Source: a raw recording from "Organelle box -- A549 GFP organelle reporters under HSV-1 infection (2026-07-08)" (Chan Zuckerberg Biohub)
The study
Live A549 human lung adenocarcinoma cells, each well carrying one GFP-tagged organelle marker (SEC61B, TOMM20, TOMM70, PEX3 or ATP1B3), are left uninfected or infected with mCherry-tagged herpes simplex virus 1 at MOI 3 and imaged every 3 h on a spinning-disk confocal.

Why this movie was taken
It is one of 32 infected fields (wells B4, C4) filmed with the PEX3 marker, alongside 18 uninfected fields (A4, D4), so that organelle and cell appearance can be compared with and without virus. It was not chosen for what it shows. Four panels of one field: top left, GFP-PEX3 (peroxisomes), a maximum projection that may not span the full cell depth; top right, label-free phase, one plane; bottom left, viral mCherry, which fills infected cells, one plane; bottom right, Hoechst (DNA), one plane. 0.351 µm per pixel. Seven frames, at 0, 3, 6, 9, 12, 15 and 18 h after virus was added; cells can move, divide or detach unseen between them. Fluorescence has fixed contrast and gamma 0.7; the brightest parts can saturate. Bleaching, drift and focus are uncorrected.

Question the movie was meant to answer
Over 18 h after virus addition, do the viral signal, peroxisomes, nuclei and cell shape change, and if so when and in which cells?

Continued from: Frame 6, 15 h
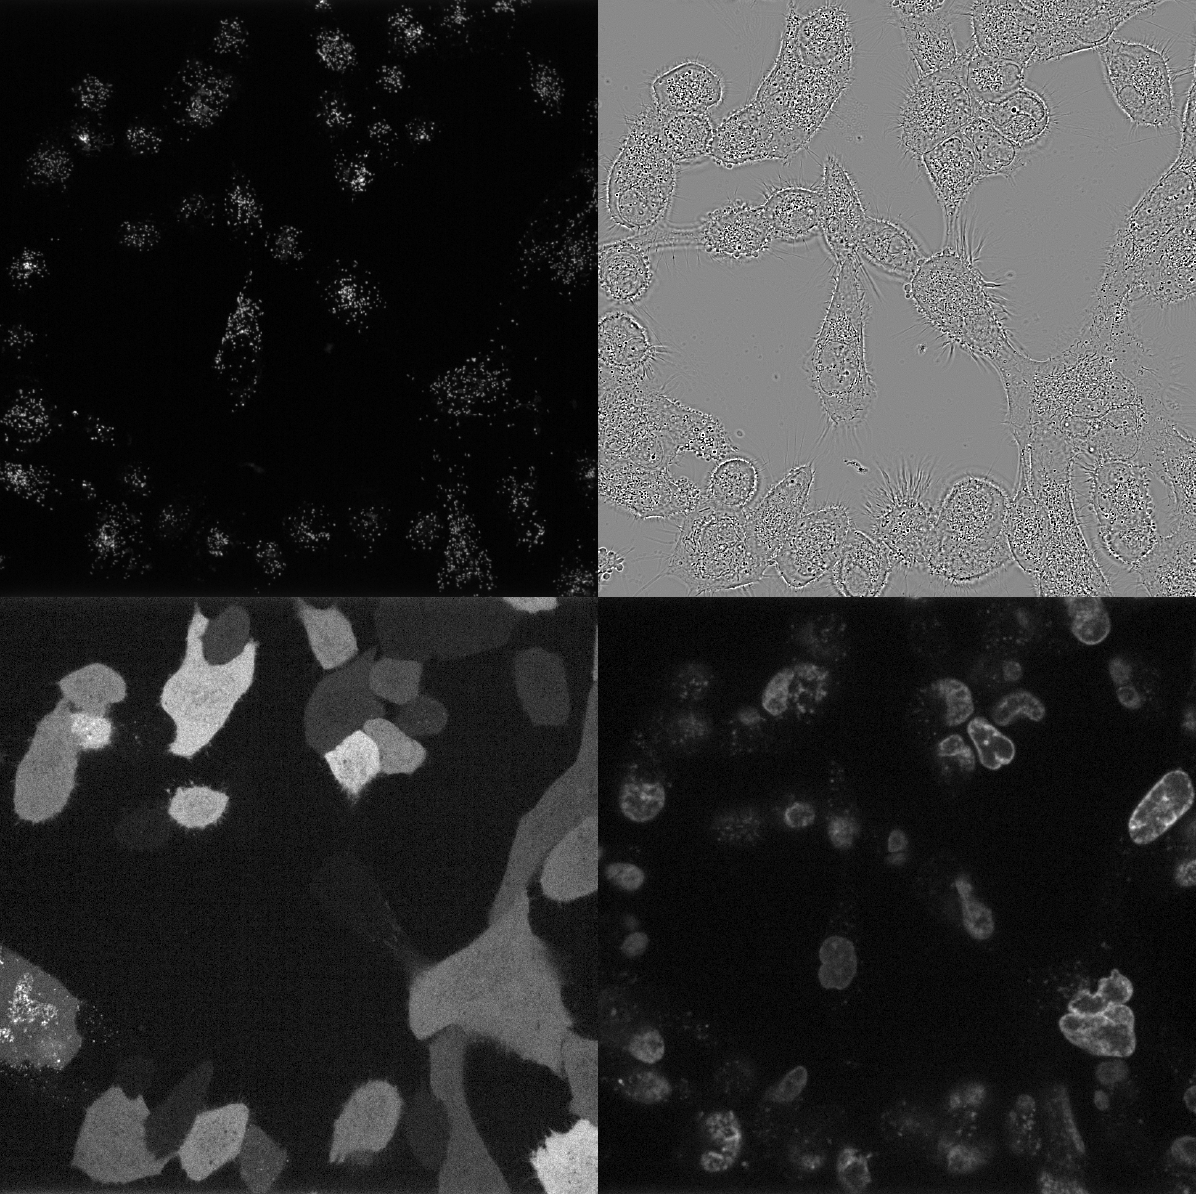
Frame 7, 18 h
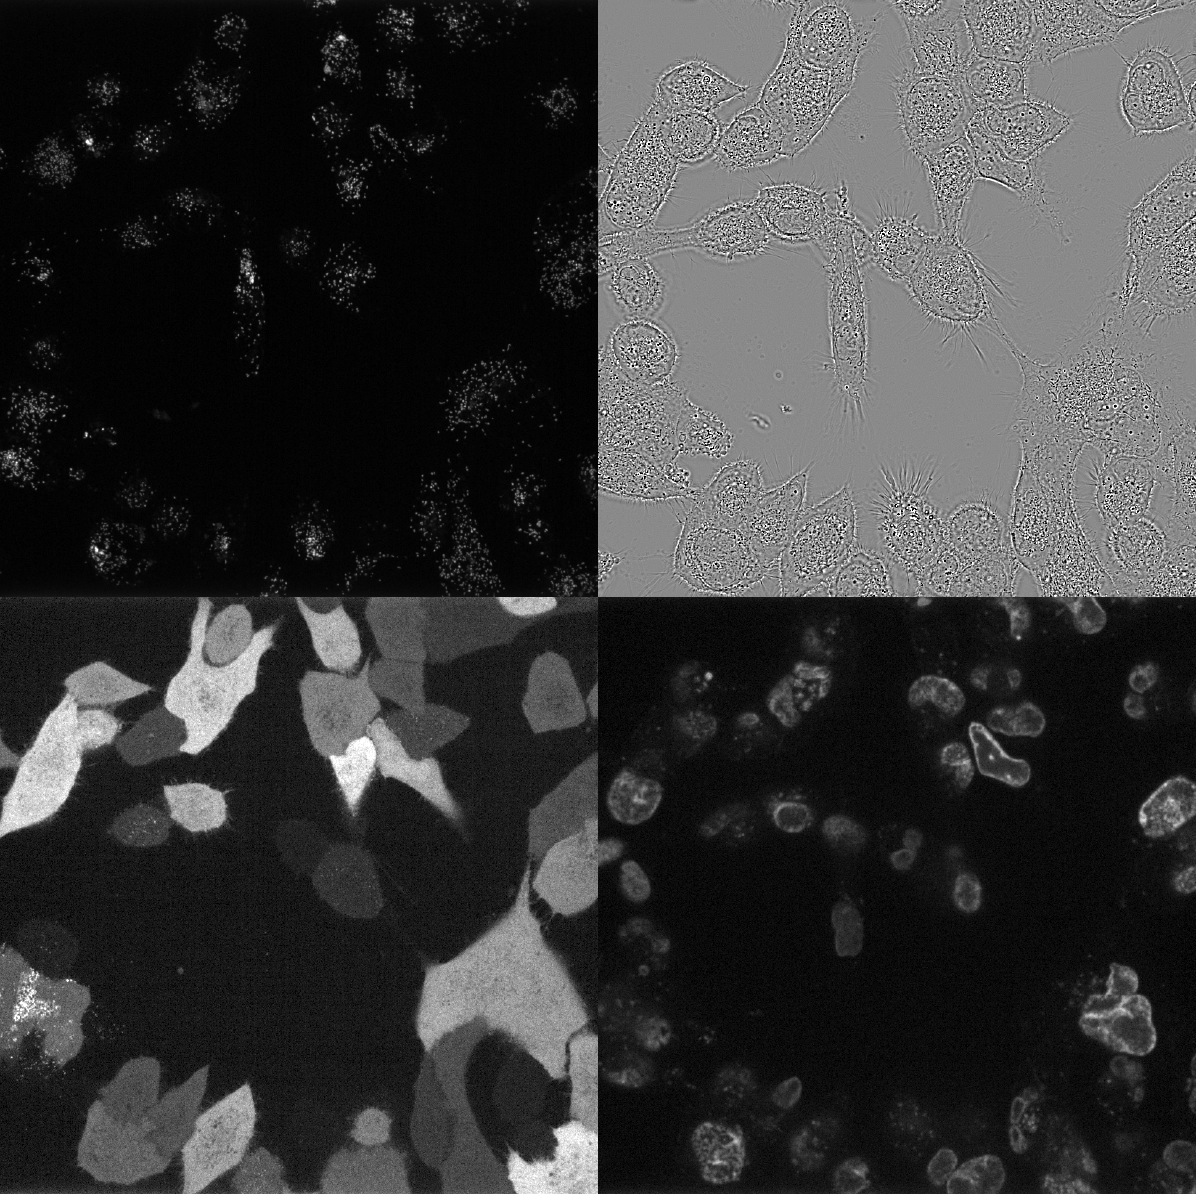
Viral gene expression now occupies nearly the whole cell population: earlier mCherry-positive cells have mostly brightened, and the central cell that was barely detectable at 15 h is clearly positive beside a fainter neighbour. Late primary infection or spread from neighbours would both fit. The narrow central cell still lacks detectable mCherry and keeps a solid nucleus, though it has thinned further.

Nuclear remodelling continues. One upper nucleus is now an elongated chromatin rim around a dark interior with a small central spot, and a lower nucleus is mottled with dark pockets, probably expanding replication compartments.

Contraction is not one-way: several positive cells have become angular or extended tapered processes, so they keep a working cytoskeleton and some adhesion. The large multinucleate cell now ends in a point, separate from dimmer neighbours above, which weakens the 15 h suggestion that it had fused with them.

mCherry specks have packed together in the left-edge cell, and fainter ones appear in other cells. Peroxisomes stay punctate and follow cell shape, so their placement shows no clear viral change. Their GFP-PEX3 signal does change: it totals less than half its 0 h level, with fewer and dimmer puncta detected, whereas uninfected fields keep or increase theirs. Lower PEX3 or peroxisome content is possible, but rounding beyond the projected depth could hide part of it.

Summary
HSV-1 enters cells, expresses its genes in waves and copies its DNA inside the nucleus; mCherry reports that expression after a delay. These A549 cells start as a nearly continuous sheet, with perinuclear peroxisomes and textured nuclei, and no mCherry is visible at 0 or 3 h. One rounded cell turns weakly positive at 6 h. About twelve cells are positive at 9 h, twenty at 12 h and thirty at 15 h; by 18 h only a few clearly lack signal. The spread in onset fits variable entry and early expression, with later transmission between cells also possible.

The sheet first closes its gaps, then opens new ones by 6 h and retracts widely from 9 h into islands and bridges. Some infected cells round while others extend tapered processes, so infected cells are still remodelling their cytoskeleton. From 9 h, and clearly by 12–18 h, chromatin in many positive cells is pushed into rims and strands, probably by expanding replication compartments, as described in other cells (PMC6832731). Peroxisomes remain punctate and largely follow cell shape, but their PEX3 signal falls.

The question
Largely answered. Viral signal clearly changes, from one cell at 6 h to nearly all by 18 h. Nuclei change in many positive cells, suggestively at 9 h and clearly at 12–18 h, while the narrow reporter-negative central cell keeps a solid nucleus. Cell shape starts to change at 6 h and changes strongly from 9 h, but reporter-negative cells retract too, so mCherry does not predict it. At MOI 3 those cells need not be uninfected.

Peroxisome placement shows no consistent change beyond cell rounding, in line with a study of HSV-1-infected fibroblasts (PMC7948757). Total PEX3 signal does change: it falls slightly by 9 h, to half by 12 h and to about 45% by 18 h. Two other infected fields also lose about half, while two uninfected fields hold or gain signal, so bleaching is not enough to explain it. Rounding beyond the projected depth may contribute. The uninfected fields also stay spread, keep solid nuclei and still divide, which ties retraction and hollowing to infected wells. Their nuclei do fade with time, so dim Hoechst alone is not a viral sign.

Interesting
1. Retraction precedes detectable mCherry in many cells. Gaps open at 6 h with one positive cell and are wide at 9 h with about twelve. A field in the second infected well also loosens by 6 h before any mCherry, but another field of this well stays closed at 6 h and opens later. Early viral proteins or lost neighbours could explain it. Compare UV-inactivated virus, and stain for an immediate-early protein such as ICP4.

2. The large multinucleate cell probably arose by fusion. At 9 h it was reporter-negative with one solid nucleus, beside a small, faintly positive cell with a hollow nucleus; at 12 h that cell is no longer separate, and the large cell is positive and contains a hollow nucleus. Its own nucleus hollows by 15 h. Confidence is moderate, because overlap or movement within 3 h could mimic this; test with a membrane marker, ICP8 imaging and shorter intervals.

3. mCherry specks in the left-edge cell appear by 9 h, cluster at 12 h, multiply by 15 h and pack together by 18 h. They could be viral assemblies or lysosomal reporter. The accumulation is fairly clear, although cell identity across 3 h gaps is not certain; their nature is unknown. Co-image LAMP1, a trans-Golgi marker and a capsid protein.

4. The PEX3 fall could mean less GFP-PEX3 made under viral host shutoff, peroxisome loss, or thicker cells. A study of other cells cites increased peroxisome biogenesis in HSV-1 infection (PMC9366835), so reporter loss need not mean organelle loss. Stain endogenous PMP70 and catalase through full-depth stacks.

